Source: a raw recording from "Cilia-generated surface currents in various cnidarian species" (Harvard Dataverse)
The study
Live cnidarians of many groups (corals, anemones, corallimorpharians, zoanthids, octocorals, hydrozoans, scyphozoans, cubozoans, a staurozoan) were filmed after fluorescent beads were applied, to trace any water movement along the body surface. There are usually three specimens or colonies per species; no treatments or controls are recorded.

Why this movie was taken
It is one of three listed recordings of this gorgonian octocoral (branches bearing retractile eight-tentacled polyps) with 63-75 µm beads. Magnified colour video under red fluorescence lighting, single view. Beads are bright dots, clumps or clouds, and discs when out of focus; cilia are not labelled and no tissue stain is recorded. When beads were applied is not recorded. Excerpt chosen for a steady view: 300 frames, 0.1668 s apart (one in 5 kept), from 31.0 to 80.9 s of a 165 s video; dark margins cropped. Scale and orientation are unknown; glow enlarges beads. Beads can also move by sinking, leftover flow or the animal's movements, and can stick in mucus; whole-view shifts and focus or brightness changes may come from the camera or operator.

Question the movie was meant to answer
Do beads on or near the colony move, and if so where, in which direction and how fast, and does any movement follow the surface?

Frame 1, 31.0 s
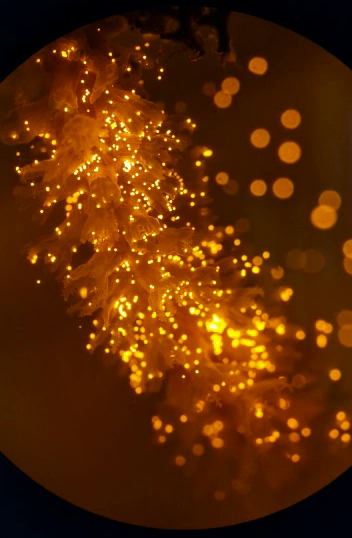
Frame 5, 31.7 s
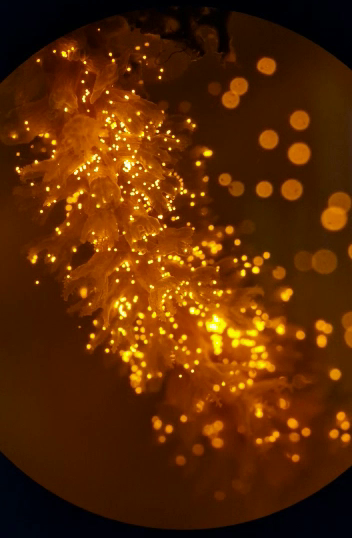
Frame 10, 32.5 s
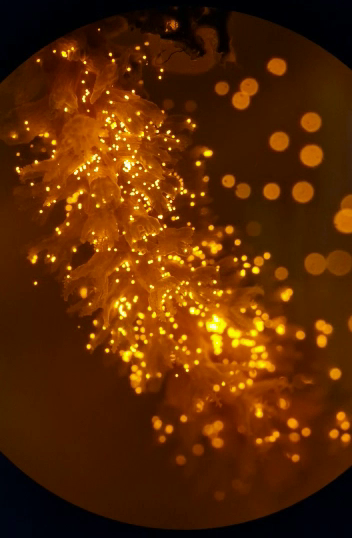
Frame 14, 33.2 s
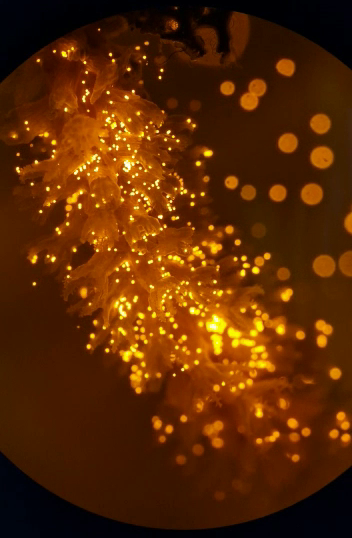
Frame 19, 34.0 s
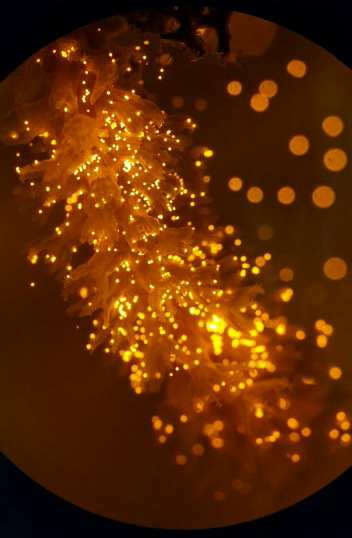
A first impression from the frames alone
Outgoing beads speed up several-fold while becoming steadily more blurred. Seen: two beads tracked off the mid-branch speed up smoothly all the way out. By eye from the close-ups, the earlier one roughly doubles its speed and the later one gains four- to five-fold. Speed rises almost in proportion to distance from the polyps, with no jump. Both discs also grow, so the beads move away from the focal plane as they accelerate. The notes credit the gain mainly to leaving the colony's wake. The growing blur allows a second cause, beads settling through a vertical shear into faster water. A near-linear rise also resembles flow leaving a stagnation zone behind an obstacle. A third bead beside the start of this path creeps for the whole excerpt and speeds up only slightly late, as it would near a stagnation point. Separating these causes matters because acceleration could otherwise be misread as pumping by the colony.

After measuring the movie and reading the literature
Outgoing beads speed up as they change depth
Two beads drifting off one gorgonian branch really do speed up two- and about five-fold, and in this one movie bead speed follows how out of focus (probably how deep) a bead is as well as how far it has travelled, which suits uneven water flow past an obstacle better than pumping by the colony.

The decisive physical tests, a depth calibration, bead sinking in still water and an inert branch cast, could not be run. What follows shows how beads move in one movie; the cause is inferred.

A gorgonian branch with open polyps sits in a shallow dish while fluorescent beads drift off its right flank. Two beads were said to speed up as their discs grow. Both do. The early one doubles its speed, 0.76 to 1.51 px per frame, as its radius grows from 6.4 to 8.0 px. The later one leaves a slow neighbour near 46 s and goes from 0.26 to 1.45. View and focus are steady, and the discs stay round. The neighbour creeps to the end.

To separate distance from depth I pooled beads. My first pool, chosen by eye, gave an R2 of 0.92 for radius. A rule-based rerun that corrects for rim vignetting gave 0.74 over 25 tracks, against 0.45 for position and 0.11 for time. Where two tracks cross one place with clearly different discs, the larger disc is faster in 32 of 32 pairs, and in 12 of 12 within seven seconds. Water farther from focus therefore appears to move faster. Pinnule shadows on one neighbouring disc suggest the beads lie behind the focal plane.

Much also speaks against depth alone. Within a mid-branch bead, distance fits as well as radius, and a joint fit keeps both. Position plus time fits the pooled mid-branch data equally well, though it predicts left-out beads worse. Fast, large discs are mostly early. One bead slows while its disc grows, another slows at constant size, and a mid-period bead is slower than its radius predicts. The radius rule underpredicts the later bead's final speed.

Sinking at one rate is not a good sole account: disc growth rises with speed across 15 tracks, as on sloping paths, if bead densities are alike. Sinking as a contributor stays open, since the authors allow up to 1 cm per minute.

Neither of the two other colonies shows the relation, and in colony 2 more beads slow than quicken. The claim is limited to this colony, dish and focus.

The source paper reports no surface currents or extending surface cilia in octocorals, this genus included; the passages read do not describe this acceleration. Slowed flow at gorgonian polyps is known from simulations (PMC10038146). The best reading is passive drift through uneven water past an obstacle. A modest caution remains: in single-view bead films, compare speeds at equal defocus before crediting a gain to the animal.

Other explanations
1) Distance from the branch alone (wake or stagnation flow): about 15%. For: linearity in x (103, 104), creeping third bead near the start. Against: at x=300 speed spans 0.77-2.29 px/frame; position predicts left-out beads badly (0.63 v 0.31); beads 27, 35 and 353 slow while moving away (1.49 to 0.90, 1.22 to 0.79, 1.21 to 0.77).
2) Time change or spatial patterning of the whole flow producing the radius relation: about 10%. For: the time correlations and track 429 above. Against: 12 of 12 near-time pairs; bead 104 accelerates late, f200-285.
3) Optical artefact for the named beads: about 3%. Round discs, steady focus. Upper beads near the rim are vignetted (27: radial 5.5, tangential 6.5; 35: 5.25 and 6.25), so their early apparent shrinkage was partly false.
4) Pumping by the colony: about 2%. Speed is lowest beside the polyps and the source finds no surface cilia or currents.
Sub-question within the best explanation, uniform sinking as the only source of depth change: about 15%. Against: growth rate rises with speed (rank correlation 0.84, 15 tracks) and differs about four-fold among moving discs (0.0097-0.0406 px/frame). This test assumes similar bead density. Sinking as a contributor stays open: the paper allows up to 1 cm/min, or 167 um/s, against roughly 110 um/s for 1.45 px/frame if a sharp 5-6 px bead is 69 um (inference).

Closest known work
PMC10038146 (opened, passages): nearest physics. Simulated flow past gorgonian branches and polyps: reduced over polyps, wrapping round the colony, recirculating downstream. Left as new: only a measured bead example in one dish, with speed against defocus. PMC13111671 (opened, passages and part of Methods): same dataset and genus, no self-made current; the passages read do not analyse this drift. PMC12377810 (opened; word search gave no match): pulsating corals, active flow. PMC9099138 and PMC11123154 (not opened, listings only): particle-tracking reviews.

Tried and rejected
Drift of view or focus: none. Rim vignetting: no for beads 103, 104, 112; yes for upper beads, hence the tangential rerun. My first pool was chosen by eye and used vignetted radii; its R2 of 0.92 fell to 0.74 with fixed rules, while the ranking of predictors held. One further small-difference pair disagreed in each version (20 of 21; 35 of 36). Early radii of 104 and 389 are contaminated; 104 and 389 still include them in checks. Track 366 radii are unstable. Projection: only image-plane speed is seen, so true speed is understated; turning into the plane is not supported. Excerpt: 1 frame in 5 and 50 of 165 s; sampling cannot create these slow trends, but later behaviour is unseen. A check output was cut off and rerun as a check.

